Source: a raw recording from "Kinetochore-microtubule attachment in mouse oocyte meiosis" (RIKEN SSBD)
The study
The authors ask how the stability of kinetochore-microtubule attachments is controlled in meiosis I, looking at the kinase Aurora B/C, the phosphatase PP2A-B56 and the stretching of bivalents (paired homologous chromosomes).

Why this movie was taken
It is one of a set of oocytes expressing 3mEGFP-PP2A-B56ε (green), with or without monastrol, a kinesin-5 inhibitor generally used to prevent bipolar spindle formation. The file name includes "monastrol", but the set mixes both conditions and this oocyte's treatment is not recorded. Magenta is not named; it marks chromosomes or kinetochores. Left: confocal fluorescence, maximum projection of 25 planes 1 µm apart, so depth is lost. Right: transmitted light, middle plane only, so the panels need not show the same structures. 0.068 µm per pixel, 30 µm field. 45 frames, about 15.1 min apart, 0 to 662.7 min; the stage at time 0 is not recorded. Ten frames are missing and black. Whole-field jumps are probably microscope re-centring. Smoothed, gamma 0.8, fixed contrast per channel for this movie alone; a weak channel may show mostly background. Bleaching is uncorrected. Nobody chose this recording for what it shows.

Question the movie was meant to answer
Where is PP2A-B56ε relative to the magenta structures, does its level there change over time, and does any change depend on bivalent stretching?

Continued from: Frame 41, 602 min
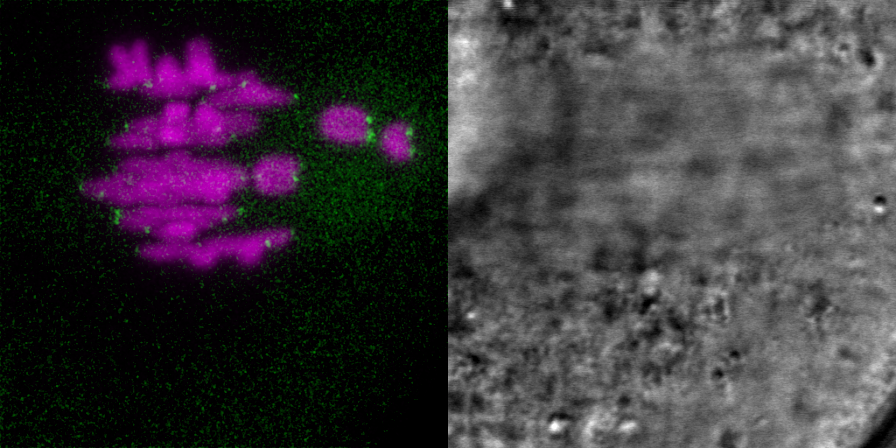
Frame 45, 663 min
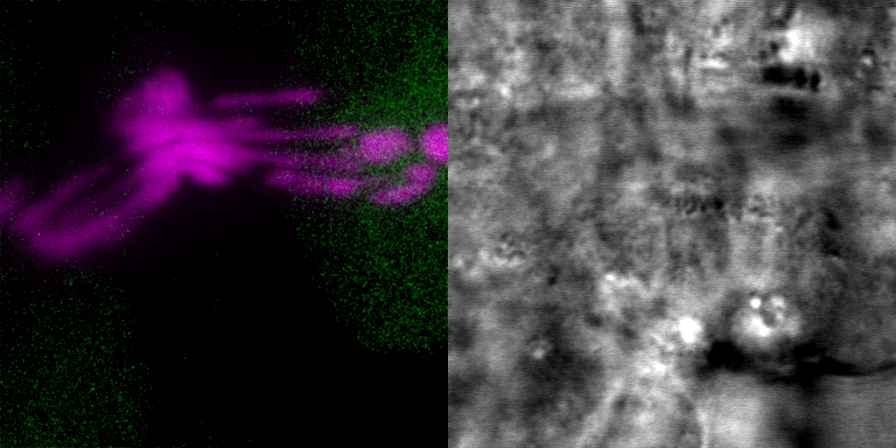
The oocyte has probably entered anaphase I about seven hours after nuclear breakdown, but is separating its chromosomes badly. The spindle lies close to the cortex: the nearest cell edge is about 20 µm from the plate's centre at 618 min and 17 µm at 633 min, as expected when an oocyte brings its spindle outward to make a small polar body. At 618 min compact bivalents still lay off the plate toward one pole with bright outward foci, suggesting that APC/C was activated despite them; mouse meiosis I can proceed despite rare misaligned bivalents [PMC3898714]. The plate then lengthens along the spindle axis, from about 13 to 16 to 19 µm by 648 min, as gaps open within it and the cell outline becomes notched. By 663 min chromosome strands span at least 30 µm and converge in a dense central knot between two separate cytoplasmic regions; two rounded bodies like the off-plate bivalents lie in one of them, perhaps unsplit. A cytokinetic furrow is probably squeezing lagging or still-linked homologues, though shape collapse of a failing oocyte is possible.

PP2A-B56ε foci, clear at 618 min, are few and faint at 633 and unrecognisable on chromosomes by 648, while diffuse signal persists. Foci had held steady from about 512 to 602 min, so bleaching alone fits poorly; kinetochore release at anaphase is likelier, although blur may contribute. This loss therefore tracks cell-cycle exit better than bivalent stretch, since stretched bivalents kept foci beforehand.

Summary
In meiosis I, a mouse oocyte must attach paired homologues to opposite spindle poles. Aurora B/C destabilises microtubule attachments and PP2A-B56 opposes it.

This oocyte kept its nucleus for about three hours, with PP2A-B56ε mostly excluded from it, then broke it down between 196 and 211 min. By 226-241 min PP2A-B56ε formed foci, probably at kinetochores, which brightened until about 300 min. Until about 452 min the bivalents individualised around a shared centre, with foci mostly facing inward, as expected of an early ball-shaped or monopolar spindle. They reorganised at 482 min, and by 512-527 min many were stretched in parallel, showing that bipolar forces were acting. A ragged plate gathered by 572 min, while compact bivalents, probably mono-oriented, stayed off it. The spindle lay near the cell edge by 618 min. The chromosomes then lengthened along the spindle axis and PP2A-B56ε foci disappeared. By 663 min strands converged on a central knot between two cytoplasmic regions, probably a faulty anaphase and cytokinesis.

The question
The movie answers this partly. PP2A-B56ε location is clear: mostly excluded from the nucleus at 0 min, then in probable kinetochore foci on bivalents (241, 422, 527 min). Its level changes. Foci appear at 226-241 min, gain about half in contrast by 301 min, lose roughly half by 512 min, hold steady to 602 min, and vanish between 618 and 648 min. The diffuse signal falls by over 80% between 301 and 512 min, so the slow fading of foci is probably bleaching rather than selective release; the final loss is too abrupt for that.

Stretch does not appear to be needed for recruitment. Foci formed and brightened before evident stretching, did not brighten when bivalents stretched, and at 527-602 min were at least as bright on compact bivalents as on many stretched ends. Other oocytes of the set agree: in one, bivalents stayed radial with inward foci that grew much brighter from 316 to about 500 min without visible stretching; in the two that divided, foci faded sharply or fell to background as homologues separated. Earlier work, as reviewed, also describes tension-independent accumulation of PP2A-B56 in meiosis I [PMC7072534]. A smaller quantitative effect of stretch remains possible, since treatments are unrecorded and projection and bleaching limit comparison.

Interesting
1. Chromosome strands bridge two cytoplasmic regions at 663 min. Homologues may still be linked by cohesin or DNA entanglement, or be caught by a furrow; light damage or the expressed protein could contribute. I am fairly sure of the bridging, unsure of its cause. Live separase sensors, Rec8 cleavage or topoisomerase II manipulation, and unexposed controls would test this.

2. The bivalents changed from a ring to a stretched stack within about an hour (452-512 min), after five hours without evident stretch, and their end foci then lay 7-8 µm apart, against about 4-5 µm in one of the other oocytes. A monopole may have become bipolar, or a bipolar spindle may have turned into view. Reduced kinesin-5 is known to impair spindle elongation and stretching [PMC12457643], so partial inhibition is one possibility. The change is clear, its cause uncertain. Labelled tubulin and poles, imaged in three dimensions with recorded monastrol timing, would distinguish these.

3. PP2A-B56ε formed broad patches beside the chromatin before nuclear breakdown (weak at 120-136 min, clear at 151, 181 and 196 min). They could be microtubule-organizing centres or cytoplasmic pockets; another oocyte of the set has strong diffuse PP2A-B56ε in the area beyond its plate where a spindle pole should lie, which slightly favours the first, but confidence is low. Pericentrin co-imaging and a GFP-only control would test this.

